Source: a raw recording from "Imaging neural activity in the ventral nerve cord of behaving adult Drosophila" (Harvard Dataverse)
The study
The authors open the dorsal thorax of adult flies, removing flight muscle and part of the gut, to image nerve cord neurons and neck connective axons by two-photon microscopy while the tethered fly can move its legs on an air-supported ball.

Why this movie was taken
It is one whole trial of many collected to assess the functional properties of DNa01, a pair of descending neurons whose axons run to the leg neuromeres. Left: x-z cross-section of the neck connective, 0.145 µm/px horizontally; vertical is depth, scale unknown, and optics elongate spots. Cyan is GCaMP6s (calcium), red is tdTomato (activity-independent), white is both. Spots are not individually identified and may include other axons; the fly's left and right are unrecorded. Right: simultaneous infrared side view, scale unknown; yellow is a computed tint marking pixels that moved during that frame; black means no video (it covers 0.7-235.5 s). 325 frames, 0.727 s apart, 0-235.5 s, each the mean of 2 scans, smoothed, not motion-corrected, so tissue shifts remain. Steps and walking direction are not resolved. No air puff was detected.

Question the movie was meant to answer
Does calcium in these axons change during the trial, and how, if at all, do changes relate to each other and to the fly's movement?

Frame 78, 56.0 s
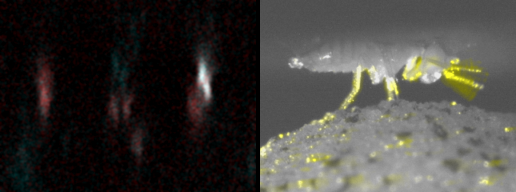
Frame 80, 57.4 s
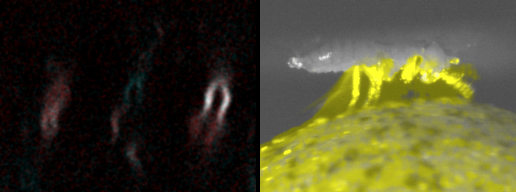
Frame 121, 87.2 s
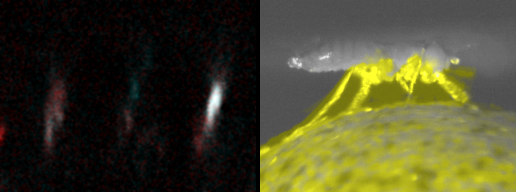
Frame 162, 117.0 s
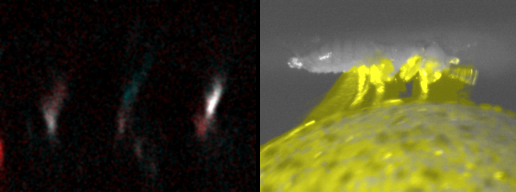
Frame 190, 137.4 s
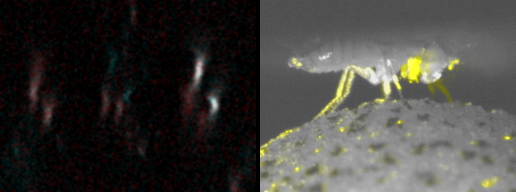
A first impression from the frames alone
The bright calcium part lies deep on one side but shallow on the other. When the weaker profile is active, its GCaMP6s concentrates at the deep end below a tdTomato-weighted part (46.5, 127.2, 161.4, 207.9 s). On the strong side the GCaMP6s-rich part is the shallower one, with a tdTomato-rich neighbour deeper. A simple mirror pair with mirror neighbours should keep the same depth order. Each side may hold two adjoining axons, and the two active ones may not be homologues; tilt, elongated optics or unequal expression are alternatives. This bears on whether the left-right comparison is really a DNa01 pair.

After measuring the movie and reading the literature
A quiet second axon probably beside each active axon
On both sides of this fly's neck the calcium signal covers only part of the labelled profile, probably because a second, much quieter labelled axon lies alongside, shallower on one side and deeper on the other; the driver line is already known to label extra neurons.

What cannot be tested comes first: there is no z-stack, tracing or single-cell label, so the number and identity of axons are inferred. What is seen is that parts of one labelled profile differ in calcium modulation.

DNa01 descending neurons come as one cell per side. The first reader noticed that in this fly the calcium-rich part lies deep on the left and shallow on the right. That is correct on 2 of 2 sides. After registration on the activity-independent red channel, green sits 2.5 rows deeper than red on the left and 1.8 rows shallower on the right in high-activity frames, with the same signs in both halves. On the left the offset reverses when activity is low; on the right it only shrinks.

Unmixing by how strongly each pixel follows its side's ratio gives a quiet part about 18 px shallower on the left (27% of red) and about 16 px deeper on the right (20%; size unstable between halves). A synthetic single axon with the same footprint, noise and clipping gives 1-2% and no consistent offset, so averaging, registration and display clipping do not produce it. Red haze from other tissue is not excluded on the left, where the parts are unresolved in x and correlate at 0.75.

Other flies, one movie each, show a quiet part clearly on 3 of 6 sides and weakly on 3. Opposite depth order is not a rule: in fly1, the only other movie clear on both sides, both quiet parts are shallow. All 8 quiet parts lie medial in raw pixels, but after tilt correction only 3 exceed 4 px and no fly has both sides clear, so I no longer use this as evidence of homology.

The interpretation splits. An active and a quieter axon in each profile is the best account (about 75%; right alone about 90%). That the active two are not homologues is not shown: a neighbour's depth order is uninformative when it varies between flies. Both active parts fall at rest, though only 5-6 rest frames were usable, the quiet parts fall slightly too, and left activity does not track ball motion. The L-R ratio correlation here is -0.32, unlike the paper's mean of +0.53.

The source paper uses one GCaMP-selected ROI per side, and I found no mention of neighbours. A later paper states that this driver occasionally labels two descending neurons per hemisphere and some ascending neurons (PMC12279373), which suffices. The practical point left is that an ROI over the whole profile would mix in 20-27% quiet red signal in this fly.

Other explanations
1. One axon per side with elongated optics: about 15% left, under 5% right. A single footprint with one ratio gives a quiet share of 1-2%, not 20-27%. Not excluded by that null: red-weighted haze from other tissue, which could form the left shallow part and the weak sides.

2. Fixed colour misalignment or scattering: under 5%. Opposite sign on the two sides of the same frames; left reverses at low activity.

3. Unequal expression along one axon: under 5% left. It changes level, not fractional swing, and the left map is flat at low activity. On the right the map does not fully flatten, so some level difference may add there.

4. Frame shear or two-scan averaging: under 5%. Shear is common to both sides; offsets survive red registration.

5. Active axons are not homologues: about 25%. Depth order alone cannot tell: it is opposite here and the same in fly1. Mediolateral order is weak evidence: all 8 raw shifts point medial, but after tilt correction only 3 of 8 sides (main right, fly1 right, fly3 left) exceed 4 px, one per fly; the rest are about -0.4 to -1.5 or 0.1 to 1.8 px. No fly shows a clear mirror pair.

6. Oblique section: not testable here. Rigid roll alone does not fit, because the active pair tilts one way and the quiet pair the other.

7. Clipping: compresses the right bright spot, but in the null gave no quiet lobe.

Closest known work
PMC12279373 (passages opened), nearest: SS00731, the same driver, "occasionally drives expression in two DNs per hemisphere", with off-target expression in some ascending neurons. Same: an extra labelled neuron per side. Differs: no neck cross-section, calcium of the extra cell or depth order in the passages read. What is left as new is only that description.

PMC6019073 (passages opened): lists SS00731 as targeting DNa01 and describes DN tracts; no second axon in the passages read.

PMC12778575 (passages opened): calcium imaging with the same hemidrivers; DNa01 as one pair correlated with ipsiversive turning.

PMC12222017 (passages opened): DNa01 matched across EM datasets; no left-right depth comparison in the passages read.

PMC6197219 (source): one ROI per side.

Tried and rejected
Rejected: colour offset, drift and shear (low- versus high-activity frames and halves); pipeline bias (one-axon null). Withdrawn: my first reading that medial placement of the quiet part on 8 of 8 sides supports homology; profile tilt explains much of it on several sides. Not found: independent activity of the quiet parts (residual lag-1 autocorrelation -0.03 and 0.10, cross-side 0.09), but dropped frames weaken this. The rest/walk test has 5-6 rest frames. Searches 23 and 26 added nothing; search 24 led only to PMC12222017.

